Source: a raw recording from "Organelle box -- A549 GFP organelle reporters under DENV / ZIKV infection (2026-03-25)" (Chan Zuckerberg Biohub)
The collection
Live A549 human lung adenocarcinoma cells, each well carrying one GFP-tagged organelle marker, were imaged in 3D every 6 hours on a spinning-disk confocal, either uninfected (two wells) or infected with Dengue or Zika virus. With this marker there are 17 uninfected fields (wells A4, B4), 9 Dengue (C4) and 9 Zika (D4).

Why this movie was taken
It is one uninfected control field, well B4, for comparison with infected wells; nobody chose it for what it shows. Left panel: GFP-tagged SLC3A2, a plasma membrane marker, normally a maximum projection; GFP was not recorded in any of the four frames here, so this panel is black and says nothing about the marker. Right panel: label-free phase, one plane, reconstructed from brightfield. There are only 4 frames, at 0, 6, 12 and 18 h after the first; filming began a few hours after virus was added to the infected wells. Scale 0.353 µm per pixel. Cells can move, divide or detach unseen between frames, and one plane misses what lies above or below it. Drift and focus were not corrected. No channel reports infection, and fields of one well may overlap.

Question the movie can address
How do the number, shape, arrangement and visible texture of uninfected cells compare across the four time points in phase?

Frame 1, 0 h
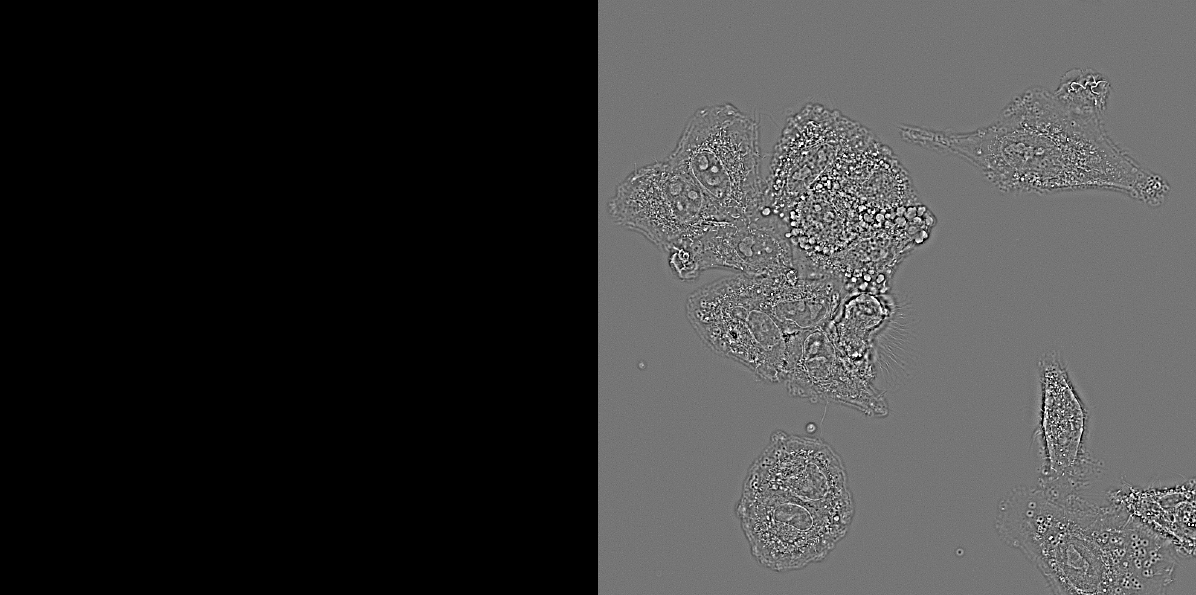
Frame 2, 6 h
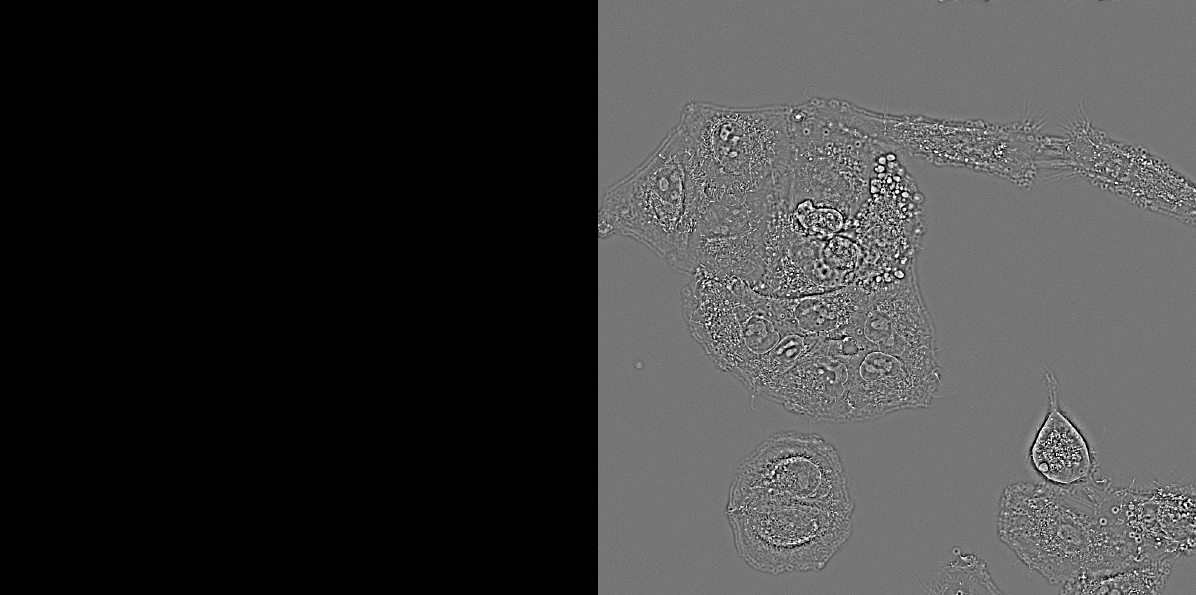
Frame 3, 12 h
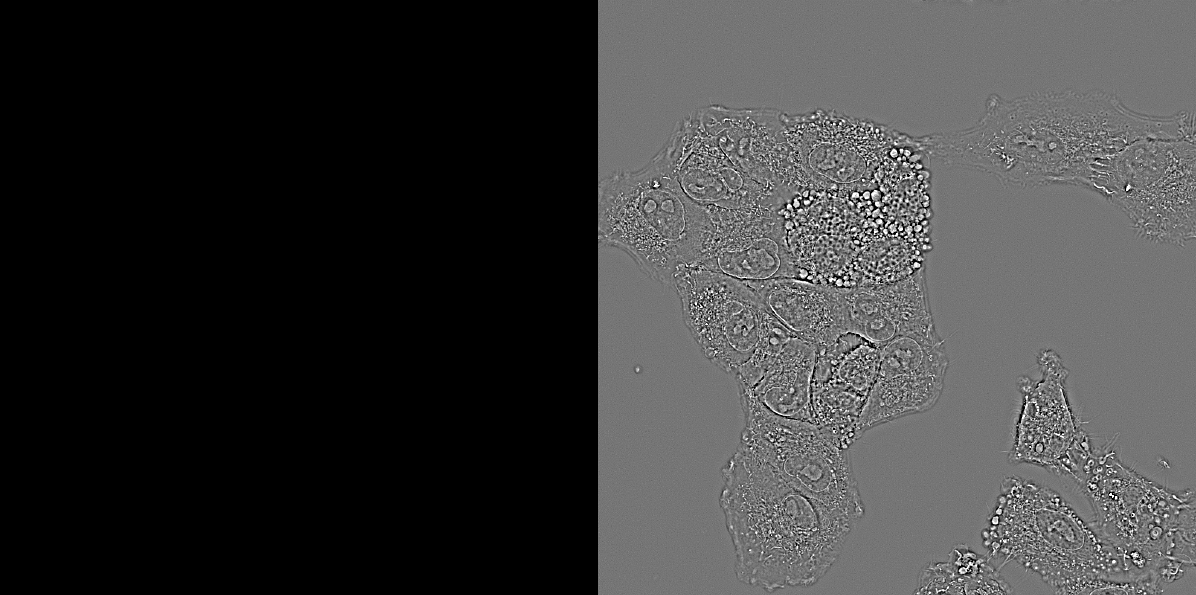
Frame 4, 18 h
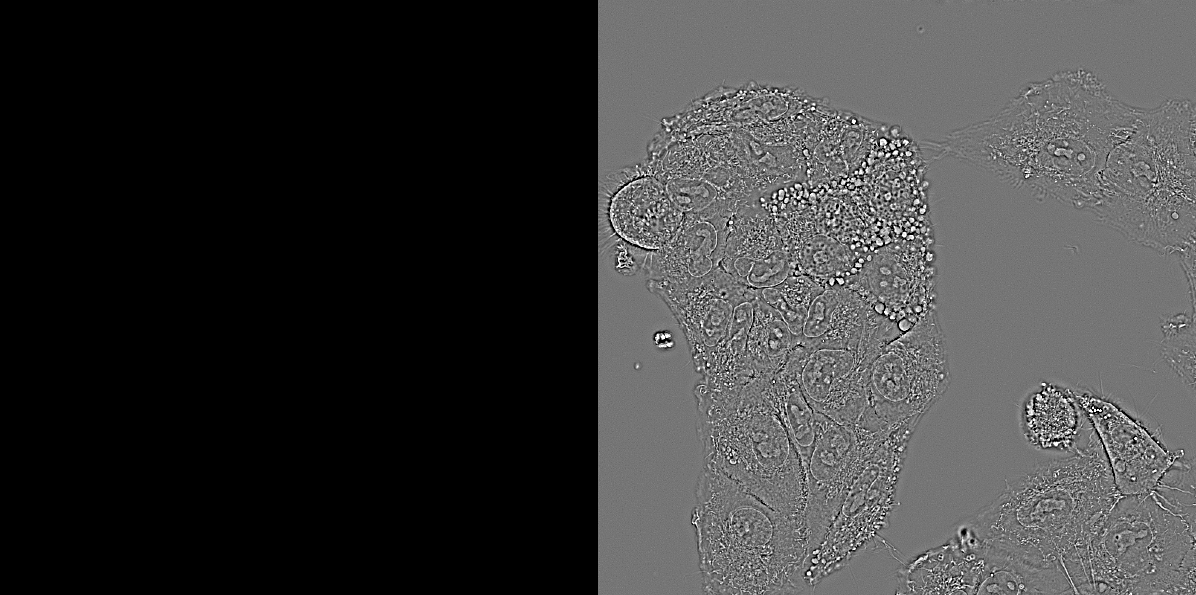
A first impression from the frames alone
Spheres look like a coat on the cell surface: resolved at the margins, dark pits over the middle, including over nuclei. At 12 h each domain carries bright spheres around its periphery and a regular honeycomb of dark dots over its centre. At 18 h similar dark dots overlie an outlined nucleus with nucleoli. Cytoplasmic lipid droplets or lamellar bodies are normally kept out of the nucleus, so dots across a nucleus must lie above or below it. One reading that joins both textures is a domed cell covered by similar small protrusions or blebs, in focus at the rim and defocused (contrast inverted) over the top. The notes left droplets and blebs equally open; this geometry tips towards a surface coat. Droplets stacked above the nucleus are not excluded. The cells last 18 h with nucleoli, so a stable blebbed state in viable cells would be unusual.

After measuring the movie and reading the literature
Some uninfected lung cancer cells wear membrane blisters
In one uninfected field a few spread A549 cells carry beads 2 to 3 micrometres wide at their edges, and in 7 of 8 similar-looking regions picked from three other fields a membrane marker outlined such beads by eye, so they are probably surface blisters rather than fat droplets, although automated tests did not confirm the match.

The decisive tests cannot be run here: this movie has no GFP, and no z-stack, lipid dye or inhibitor is available. Automated matching of phase spheres to membrane rings in sister fields did not succeed. What follows rests mainly on looking.

A few cells in this uninfected A549 island look covered in beads. In both late frames the beads bulge past the free edge into clear medium, and the middle of the patch is a honeycomb with dark dots. The honeycomb is denser than the texture of three ordinary nuclei (23-25 versus 11.9-16.3 dark dots per 100 µm2), but it holds nearly as many bright dots, so "bright rim, dark centre" is too neat. At 18 h dots cross one nucleus by eye, yet counting barely separates it (17.3).

The reader proposed a surface coat. I enlarged 8 sphere-rich regions, chosen by appearance, in three sister fields; in 7 the SLC3A2-GFP membrane marker outlines dark-centred bumps at the edge. In one of them GFP rings also lie over the nuclear area while phase shows bright spheres at the margin and dark dots inside the nucleus, matching the proposed geometry. The GFP is a maximum projection, so it cannot place central rings on the top surface, and phase reconstruction or clipping may make some dark dots. Separate bumps at the edge in both channels are harder to produce that way.

For 13 hand-picked spheres mean GFP formed a ring (70.6, 94.8, 73; 12 of 13 above 1.1), but it did not beat displaced points (p=0.20), and nine others gave no effect (p=0.58). Only 1 of 7 regions passed an automated test, uncorrected, and five scored below their null; other detectors were non-specific. Neighbouring blebs and channel offset weaken these tests; they still do not support the match.

I commit to membrane blebs for the rim spheres (0.82) and, less firmly, to out-of-focus blebs for the central dots (0.6). Both are inferred for this movie. Cause, lifetime and viability are untested; nuclei and nucleoli argue against apoptosis without proving it. Similar cells occur in two uninfected fields of another well, so infection is not required.

The record does not mention blebs. The nearest paper I opened reports 0-5% spontaneously blebbing cells in untreated HT1080 cultures (PMC10778383); spontaneous free-edge blebs (PMC4773234) and whole-surface puffs after abLIM1 loss (PMC6056535) are also known. What remains new is only the A549 setting, not found in a limited search. The practical use is a caution against scoring such beads as lipid droplets from phase alone.

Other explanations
1. Cytoplasmic lipid droplets or lamellar bodies at the rim (about 0.10). For: round, bright, refractile; A549 make both. Against: they should not bulge past the edge with an SLC3A2 outline (7 of 8 regions by eye). No lipid dye; some interior specks may be droplets.
2. Internal vacuoles or macropinosomes with marker (about 0.06). For: would give rings in a maximum projection, including central ones. Against: would not form separate bumps at the free edge.
3. Dark dots over the nucleus are chromatin or reconstruction texture (about 0.35 for that part alone). For: density near ordinary nuclei (17.3 versus 11.9-16.3). Against: discrete by eye and over the nucleolus; adjacent nucleus lacks them.
4. Apoptotic blebs (about 0.05 as the type of bleb). Against: spread cells with nuclear outlines and nucleoli; sphere-rich cells in 4 of 4 frames. No death marker.
5. Processing: phase reconstruction and clipping can make bright/dark fringes and invert contrast, so the central dots could be partly produced this way. Maximum projection can superimpose rings from different depths, so it cannot by itself place central rings on the top surface. Neither readily makes separate bumps outlined in both independent channels. Frames are not repeats.

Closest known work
Nearest: PMC10778383 (opened, passages): untreated HT1080 cultures contain 0-5% spontaneously blebbing cells among normal neighbours, linked to vimentin depleted from the periphery. Same: a blebbing minority in an untreated cancer line. Differs: fibrosarcoma. What is left as new is only the cell line and setting: A549 islands, blebs at margins and possibly over the top.
PMC4773234 (opened, passages): mesenchymal precursors bleb spontaneously, all round after seeding, later at the leading edge. Same: non-apoptotic, free-edge blebs. Differs: cell type; dynamics filmed.
PMC6056535 (opened, passages): abLIM1-depleted RPE1 cells show tiny puffs all over and at the edge, controls much fewer. Same: whole-surface puffs in epithelial cells. Differs: knockdown.
PMC2702389 (opened, passages): untreated A549 carry many microvilli; no bleb coat in the passages read.
Not opened, abstracts only: PMC6414319 (hESC dynamic versus apoptotic blebbing); PMC13613449 (A549 blebs/GPMVs as membrane source).

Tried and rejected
All tests against or uninformative. Radial GFP profile at phase blobs: no consistent ring over control, 5 regions, two versions; interior granules were picked too. GFP-phase cross-correlation: blebbed rims 0.21-0.33, smooth rims 0.08-0.32, not specific; nothing over 4 nuclear boxes. Automated rim ring test: 1 of 7 blebbed regions at p<0.05, 5 of 7 below null mean; 7 of 8 smooth regions had too few bright spheres (0-4) to test; the one tested (ZIKV_4 frame 4) p=0.29. GFP ring template: blebbed 0.36-1.54, smooth 0.13-1.49, phase-randomised sham 1.0-1.2 per 100 µm2; it also fails on rings plain to the eye, so it cannot count as a negative. First hand-picked profile invalid from empty bins, repeated in a check (p=0.20 and 0.58). Not run, call budget spent: blinded scoring, enlargement of the two remaining fields, tracking. Cannot be run here: z-stack refocus, lipid dye, inhibitor, death marker.

